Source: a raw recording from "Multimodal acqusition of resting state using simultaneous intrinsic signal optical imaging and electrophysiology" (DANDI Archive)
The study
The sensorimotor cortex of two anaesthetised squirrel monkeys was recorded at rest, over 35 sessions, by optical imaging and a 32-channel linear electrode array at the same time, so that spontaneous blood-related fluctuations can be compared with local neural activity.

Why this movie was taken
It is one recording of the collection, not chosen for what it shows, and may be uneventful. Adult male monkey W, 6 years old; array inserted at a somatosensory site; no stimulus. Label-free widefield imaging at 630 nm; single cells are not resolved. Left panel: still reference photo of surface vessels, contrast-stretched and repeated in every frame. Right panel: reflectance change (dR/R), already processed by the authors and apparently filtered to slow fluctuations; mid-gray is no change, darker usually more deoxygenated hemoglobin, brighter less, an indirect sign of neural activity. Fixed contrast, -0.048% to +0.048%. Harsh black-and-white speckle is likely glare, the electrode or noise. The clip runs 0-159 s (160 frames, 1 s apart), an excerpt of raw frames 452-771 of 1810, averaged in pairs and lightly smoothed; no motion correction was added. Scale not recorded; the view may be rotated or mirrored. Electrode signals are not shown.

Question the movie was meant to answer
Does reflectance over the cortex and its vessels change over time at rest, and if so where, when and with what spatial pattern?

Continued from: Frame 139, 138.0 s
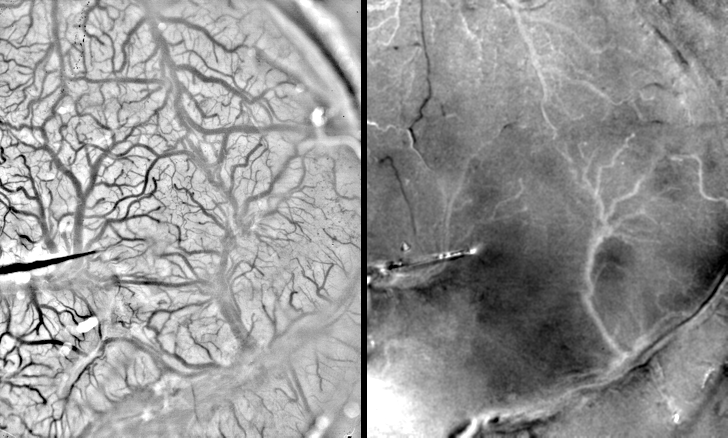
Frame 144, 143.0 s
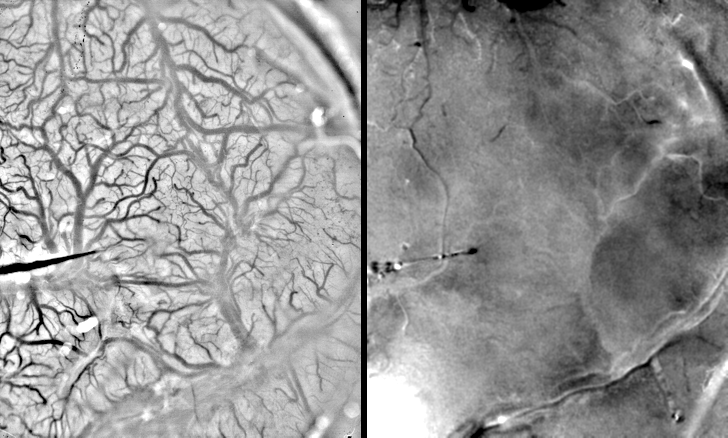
The cortex switches its supply domains again: the central cortex clears its deoxygenated blood while the far territory deoxygenates or fills with blood. The central dark zone fades largely in place from 140 s, last beside the tip and near the marginal vessel, without a clear travelling front. In the far territory, the inner patch and a zone at the outer margin widen and nearly merge by 143 s. Their edge follows the bordering course, whose brightness lingers until about 142 s, when the enclosed tissue is darkest. A vein still clearing oxygen-rich blood could do this, but a constricted artery beside undersupplied tissue fits at least as well. Vasomotion or opposing local activity could drive this, and the fixed frame average exaggerates the opposition.

On the electrode side, the trunk's second pale strip fades by 142 s, leaving a narrow line continuous with the upper-left line and apparently curving past the electrode. That course favours a separate artery beside the vein. A branch beyond it, dark at 125 s, turns bright by 142–143 s, possibly constricting, though the tip flips contrast too and motion may contribute.

The top trunk loses its brightness and nearby tissue darkens, but the saturated black edge may be artefact.

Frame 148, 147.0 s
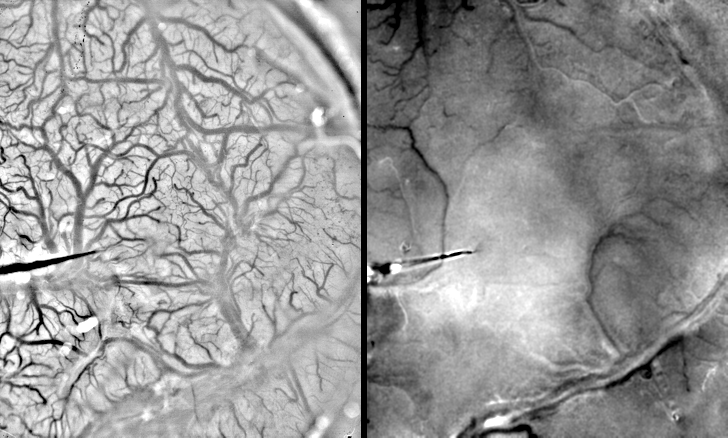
The cortex reverses the state of its supply domains, and the far territory begins to recover as the line along its border turns dark. The inner patch of that territory is darkest around 142–144 s and then softens. From 145 s the bordering line darkens, with fine branches reaching from it into the territory by 147 s. This is the thin lane that was dark beside bright tissue earlier, not the broad lane of 105 s, so arterial dilation ahead of reoxygenation fits; deoxygenated blood draining from the inner patch through small veins would look similar. The paired lines near the marginal vessel could be artery beside vein, or motion.

The central cortex brightens, first beside the electrode (144–145 s), then up to the marginal vessel and the bordering course by 147 s. The far corner loses its intense brightness and the tissue next to it darkens. Vasomotion or changing local activity could drive this exchange.

The upper-left line and the line along the trunk darken nearly together from about 143 s, and the curved continuation past the electrode flips from bright to dark after 144 s. Dilation of one artery, or deoxygenated blood running down a vein, would fit.

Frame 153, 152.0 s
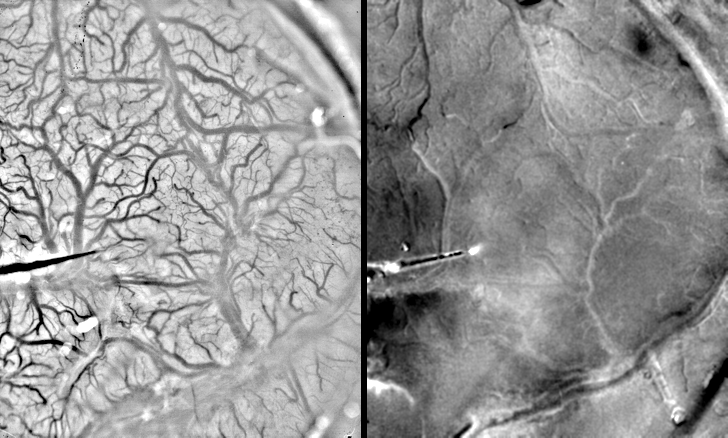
The cortex loses the contrast between its central and far domains while two regions on the electrode side, the tissue across the electrode and that around the upper-left branch, deoxygenate or fill with blood. Central brightness holds to about 149 s, then fades in place, lasting longest in the tissue between the tip and the marginal vessel. Across the electrode, darkening starts at the outer end by 149 s and deepens to 152 s, stopping at the vessel band, perhaps a supply limit. The upper-left tissue darkens strongly over the same 148–152 s, so the two share a timing although the vessel band separates them.

The bordering course changes from a dark band at 148 s to a narrow bright line from 150 s, then brightens along branches reaching toward the top by 152 s. The central tissue was bright seconds earlier, so delayed oxygen-rich venous outflow could explain it; the enclosed far tissue stays mildly dark, so arterial constriction fits too.

The trunk beside the electrode gains a pale strip at 150 s, and the adjoining upper-left segment brightens by 152 s while its upstream part stays dark. The tip's flip to bright and the embossed fine vessels suggest motion contributes.

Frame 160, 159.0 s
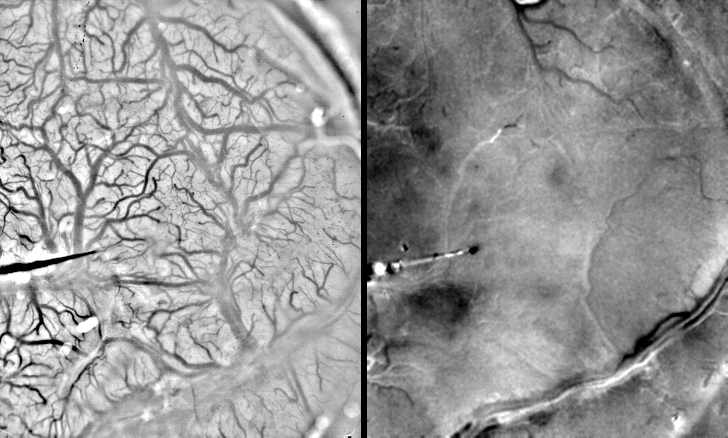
The cortex changes domains once more: the central cortex gains oxygenation from 156 s while the tissue around the upper-left branch, dark since about 150 s, stays deoxygenated or filled with blood in patches. At 156 s two pale arms join the electrode-side trunk in a Y; the arm from the dark tissue then fades, while the arm curving in from the brighter central cortex stays pale longer. The curving arm behaves as a vein carrying its territory's blood. The other arm's brightness may come from a converging vein, from the narrow artery-like line that follows it, or from both.

Across the electrode, the dark zone, deepest around 155 s, recovers from its outer end, leaving a compact patch near the tip that shrinks by 159 s, so recovery again trails inward. A small dark spot appears in the central cortex from 156 s, possibly focal oxygen use or blood filling.

The bordering course loses its brightness, and a thin dark line emerges along its edge by 158–159 s; the top vessel's branches also darken. Near-synchronous arterial dilation is plausible, but the tip flips to dark by 156 s and the marginal vessel's paired edges sharpen, so motion probably contributes.

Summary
The anaesthetised cortex redistributes blood and oxygen among neighbouring vascular territories at rest. Arterioles set the supply, neurons and glia consume oxygen, and veins carry blood away, here about 2 s later where it could be followed. At 630 nm, darkening probably reports more deoxyhemoglobin, though added blood volume can look alike.

The far territory, dark at 0 s, darkened strongly again around 40, 87 and 142 s. It often opposed the central cortex, as at 30, 37, 99 and 133 s. Part of that opposition is imposed, because every frame's average is held at neutral and any cortex-wide swing has been removed. Darkening crossed the electrode region as a front at 18–30 s and 97–99 s, but a similar start at 104–112 s stayed weak without a clear front, and the 30–37 s reversal was largely standing. Small dark patches formed in place at 49–52 s. The curving arm of the electrode-side trunk followed its tissue, most clearly at 12–15 and 99–104 s; along the far territory's border such a delay was not consistent. By 159 s the central cortex was brighter, with dark patches around the upper-left branch and across the electrode.

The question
The movie clearly answers that reflectance changes at rest, and partly answers where, when and in what pattern. Tissue domains brighten and darken over seconds to tens of seconds, often bounded by vessels and out of step with each other: compare the central and far territories at 99 and 133 s, and the far vessel tree at 46 and 159 s. Standing exchange, occasional fronts, focal patches and some delayed venous changes all occur. Whether the whole cortex also rose and fell together cannot be answered, since that component is absent, so systemic blood pressure or breathing effects are not excluded. Neural origin is not answered, because electrode signals are not shown. Vessel identities remain uncertain, slight motion embosses vessels at times, and only fluctuations of about 0.01–0.1 Hz remain, so filtering shapes the rhythm.

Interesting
1. The far territory's strong dark phases came about 47 and 55 s apart, while the tissue across the electrode fluctuated mainly with periods of 12–18 s. Local regions with their own slow rhythms are known from human cortex near 0.1 Hz (PMC6099526). Separate vascular or arousal-related rhythms are possible, but confidence is low with so few cycles and a filtered signal. Spectra of unfiltered full recordings, with blood pressure and breathing, would test it.

2. The bordering course holds two lanes with different timing: a thin one on the far-territory side and a broader one beside it (55–72 s, 99–106 s). The thin lane tends to be dark when the far tissue is bright and bright when it is dark, without delay, which fits an artery better than a vein draining that tissue. The line also recurs in two other recordings of this cortex, so it is anatomy rather than motion. Confidence in two lanes is good, in artery beside vein moderate; unmixed streams in one vein remain possible. Flow imaging and multiwavelength oximetry would test it.

3. Tissue across the electrode repeatedly formed a compact domain: dark near 97 s, bright at 133 s, dark at 155–159 s. Its recurrence is clear; a local neural module, supply unit or insertion effect could explain it. Comparing local field potentials and spiking with its reflectance, and imaging before insertion, would distinguish these.

